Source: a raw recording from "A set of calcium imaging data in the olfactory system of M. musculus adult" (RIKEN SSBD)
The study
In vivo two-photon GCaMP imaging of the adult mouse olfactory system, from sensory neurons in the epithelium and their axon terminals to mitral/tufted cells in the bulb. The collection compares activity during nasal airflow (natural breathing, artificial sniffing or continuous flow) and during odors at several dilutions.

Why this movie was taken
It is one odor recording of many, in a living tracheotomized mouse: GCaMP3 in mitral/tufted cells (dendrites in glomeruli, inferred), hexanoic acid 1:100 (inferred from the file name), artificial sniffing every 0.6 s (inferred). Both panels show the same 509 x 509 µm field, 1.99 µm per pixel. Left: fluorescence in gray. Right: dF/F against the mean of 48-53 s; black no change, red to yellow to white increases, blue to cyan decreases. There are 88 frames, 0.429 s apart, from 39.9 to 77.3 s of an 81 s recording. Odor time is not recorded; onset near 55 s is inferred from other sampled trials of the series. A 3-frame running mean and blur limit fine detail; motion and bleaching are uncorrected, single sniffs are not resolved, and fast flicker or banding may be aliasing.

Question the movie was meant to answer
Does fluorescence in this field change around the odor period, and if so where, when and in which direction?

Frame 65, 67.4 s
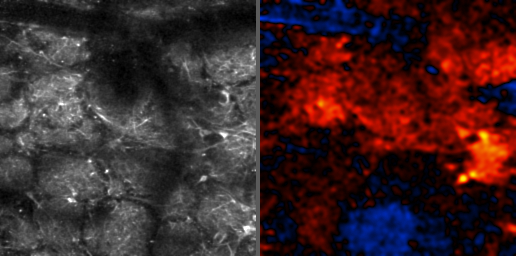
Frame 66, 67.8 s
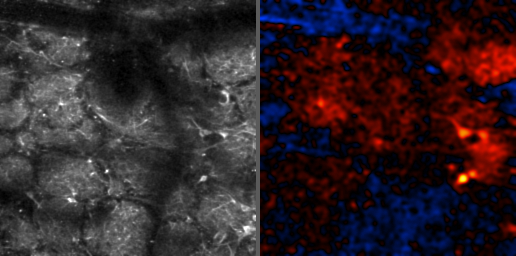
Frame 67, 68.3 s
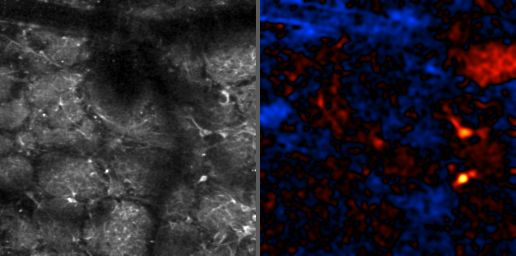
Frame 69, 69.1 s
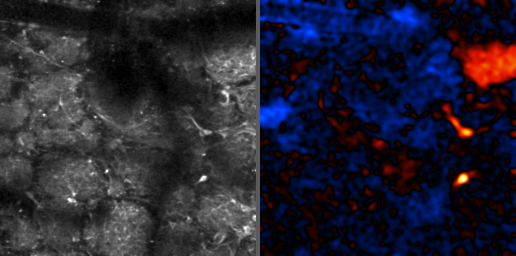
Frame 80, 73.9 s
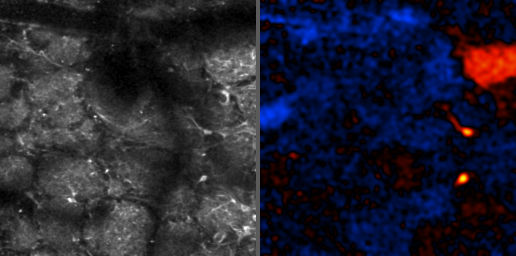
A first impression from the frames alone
Two single cells stay active for seconds after the neighbouring glomerulus has switched off. The frames show both cell bodies bright against neuropil that has returned to reference by 69.1 s. Both strengthen after the collapse, peaking around 70-71 s, and the upper cell's thin process stays bright too. A thin process should clear calcium faster than a soma, so continued firing is likelier than slow clearance. Intrinsic bursting is known in external tufted cells, but the cell type here is not established. The cells may belong to another, still active glomerulus, or may sustain firing themselves.

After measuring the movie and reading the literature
Two bulb cells brighten when odor ends
In three of three recordings of one mouse olfactory bulb, the same two small cells beside a strongly odor-driven glomerulus got brighter as that glomerulus went dark at the presumed end of the odor, and stayed bright for seconds.

The tests that would settle the cause could not be run: no movie with another odor duration, another odor or a blank was available, and there are no spikes or cell fills. What follows concerns two cells in one field of one mouse, in three trials, with odor timing inferred.

When the odor-driven glomeruli go dark, two small cells beside the brightest one get brighter. The first reader saw them still lit after 68 s and suggested continued firing. The brightness is real, but the more telling event is a new rise at offset. In raw fluorescence the lower cell goes from 1.24 to 2.08, 1.35 to 2.16 and 0.59 to 0.93 dF/F in the three trials; the upper cell body from 0.78 to 1.42, 0.92 to 1.57 and 0.56 to 1.05. Baseline steps never exceed 0.15. Of 136 bright compact spots in the field, these two alone rise in all three trials. Masks drawn on one trial work on the others. Motion, duplicated frames and clipping do not explain it, and the three-frame average cannot create it.

Several things went against a stronger claim. The order of events is not resolved: the lower cell begins to climb while the glomerulus is still falling. How little the upper cell responds during the odor depends on neuropil subtraction. Its cell body also decays slowly, with time constants of 1.9-4.3 s, so only its thin process and the lower cell argue firmly against slow clearance. Trial 4 is weaker and less sustained. No reliable dip below baseline shows the cells being inhibited by odor.

An OFF response of juxtaglomerular, probably tufted, cells is the best account. Rebound from inhibition is a candidate, not a finding. The parent glomerulus is unknown: the upper-right glomerulus also stays raised after odor, but its fluctuations match the upper cell in only two of three trials, and the process could not be followed into a glomerulus.

OFF cells of this sort are known. PMC3578271 reports them as 3% of responding juxtaglomerular neurons, with rebound firing in 4 of 7 inhibited cells, and PMC6397952 reports mitral/tufted cells tuned to concentration decreases. What remains is modest: inferred mitral/tufted labelling, paced sniffing, and OFF activity lasting seconds. The source paper could not be read, and two older papers on persistent mitral activity were not accessible.

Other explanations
1. Slow calcium clearance or saturation: 0.03 for the rise, since fluorescence increases in raw traces; up to 0.2 for part of the upper soma's later plateau, given its slow falls.

2. Unmasking by the loss of neuropil glow: 0.03. Raw fluorescence itself rises while the ring falls. Ring subtraction does enlarge the step and shrinks the upper cell's odor response, so calling that cell purely OFF is not secure.

3. Motion or focus: 0.02. Shifts 0.2 px or less; only 2 of 136 spots rise in all trials.

4. Spontaneous bursts falling after odor by chance: 0.07. For: the upper cell dips and brightens again in trial 4, and baseline fluctuations exist. Against: same timing in 3 of 3 trials.

5. The cells follow another glomerulus that is active after odor: 0.3, compatible with OFF activity. For: the upper-right glomerulus stays at about 0.3-0.8 after offset in all trials, and in trial 5 it too rises across offset over hundreds of pixels. Against: fast fluctuations match the upper cell at r 0.64 and 0.44 but -0.31 in trial 4; the process runs up and left with no resolved tuft.

6. Self-sustained firing begun by the odor (first reader): 0.15 as a full account. It does not predict an added step at offset.

7. Recovery from suppression elsewhere: the lower-centre glomerulus, dark during odor, also yields small post-offset blobs. This shows that offset recovery occurs in the field, but not that these cells were inhibited.

8. Unhealthy calcium-loaded cells: 0.03. Lower cell returns to 0.0-0.6 by the last frames.

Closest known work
Nearest: PMC3578271 (opened), juxtaglomerular neurons in mouse bulb, two-photon calcium imaging in vivo. Same: OFF cells whose calcium rises at odor offset, tested with three odor durations; 3% of responding cells; inhibited cells that resume firing at offset, 4 of 7 with rebound. Differs: synthetic dyes, mixed cell types, typically 2-s pulses, OFF responses described as transient. Left as new: mitral/tufted GCaMP3 labelling and artificial sniffing (both inferred), a roughly 12-s odor response and an OFF rise lasting seconds, with both an ON and an OFF phase in one cell.

PMC6397952 (opened). Same: a subset of mitral/tufted cells responds to falls in odor concentration. Differs: spikes on the single-sniff scale, concentration steps.

PMC6597857 (opened). Same: mitral excitation outlasting sensory input. Differs: single inhalations, not odor removal.

PMC8059884 (opened). Same: some glutamate signals onto mitral/tufted dendrites return slowly after odor. Differs: input signal. Its references name Matsumoto 2009 (persistent mitral discharge) and Patterson 2013 (odor afterimage); PMC3761593 was not in the open collection, the other was not found. Neither read, and either could narrow the novelty.

PMC3610170 (opened). Same: apparent responses at odor offset. Differs: awake mice, explained by sniff bursts; sniffing here is artificial (inferred).

PMC4219419 (opened): no passage matched the terms searched.

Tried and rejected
Could processing have made it? A three-frame running mean cannot create a rise lasting seconds, but it blurs timing by about 0.4 s; gamma was inverted; clipping can only lower the lower cell's peak; the file ends at 77.3 s and truncates durations. The movies are one field and one odor, an excerpt of 39.9-77.3 s.

Circular selection: rejected, masks from each trial work on the others. Neuropil subtraction as the cause: rejected, raw steps remain and six subtraction variants agree. Chance pick of a spot: 2 of 136 in all three trials. Motion and duplicate frames: rejected.

Withdrawn from my first version: that the rise clearly follows the glomerulus's fall (order unresolved); that the upper cell is close to purely OFF (depends on subtraction); the 0.4-s time constant, which came from a near-baseline trace in trial 4; and silence about the upper soma's slower falls.

Inconclusive: correlation with the upper-right glomerulus; common drive of the two cells; tracing dendrites. Searches for the source paper failed and the last search was refused.

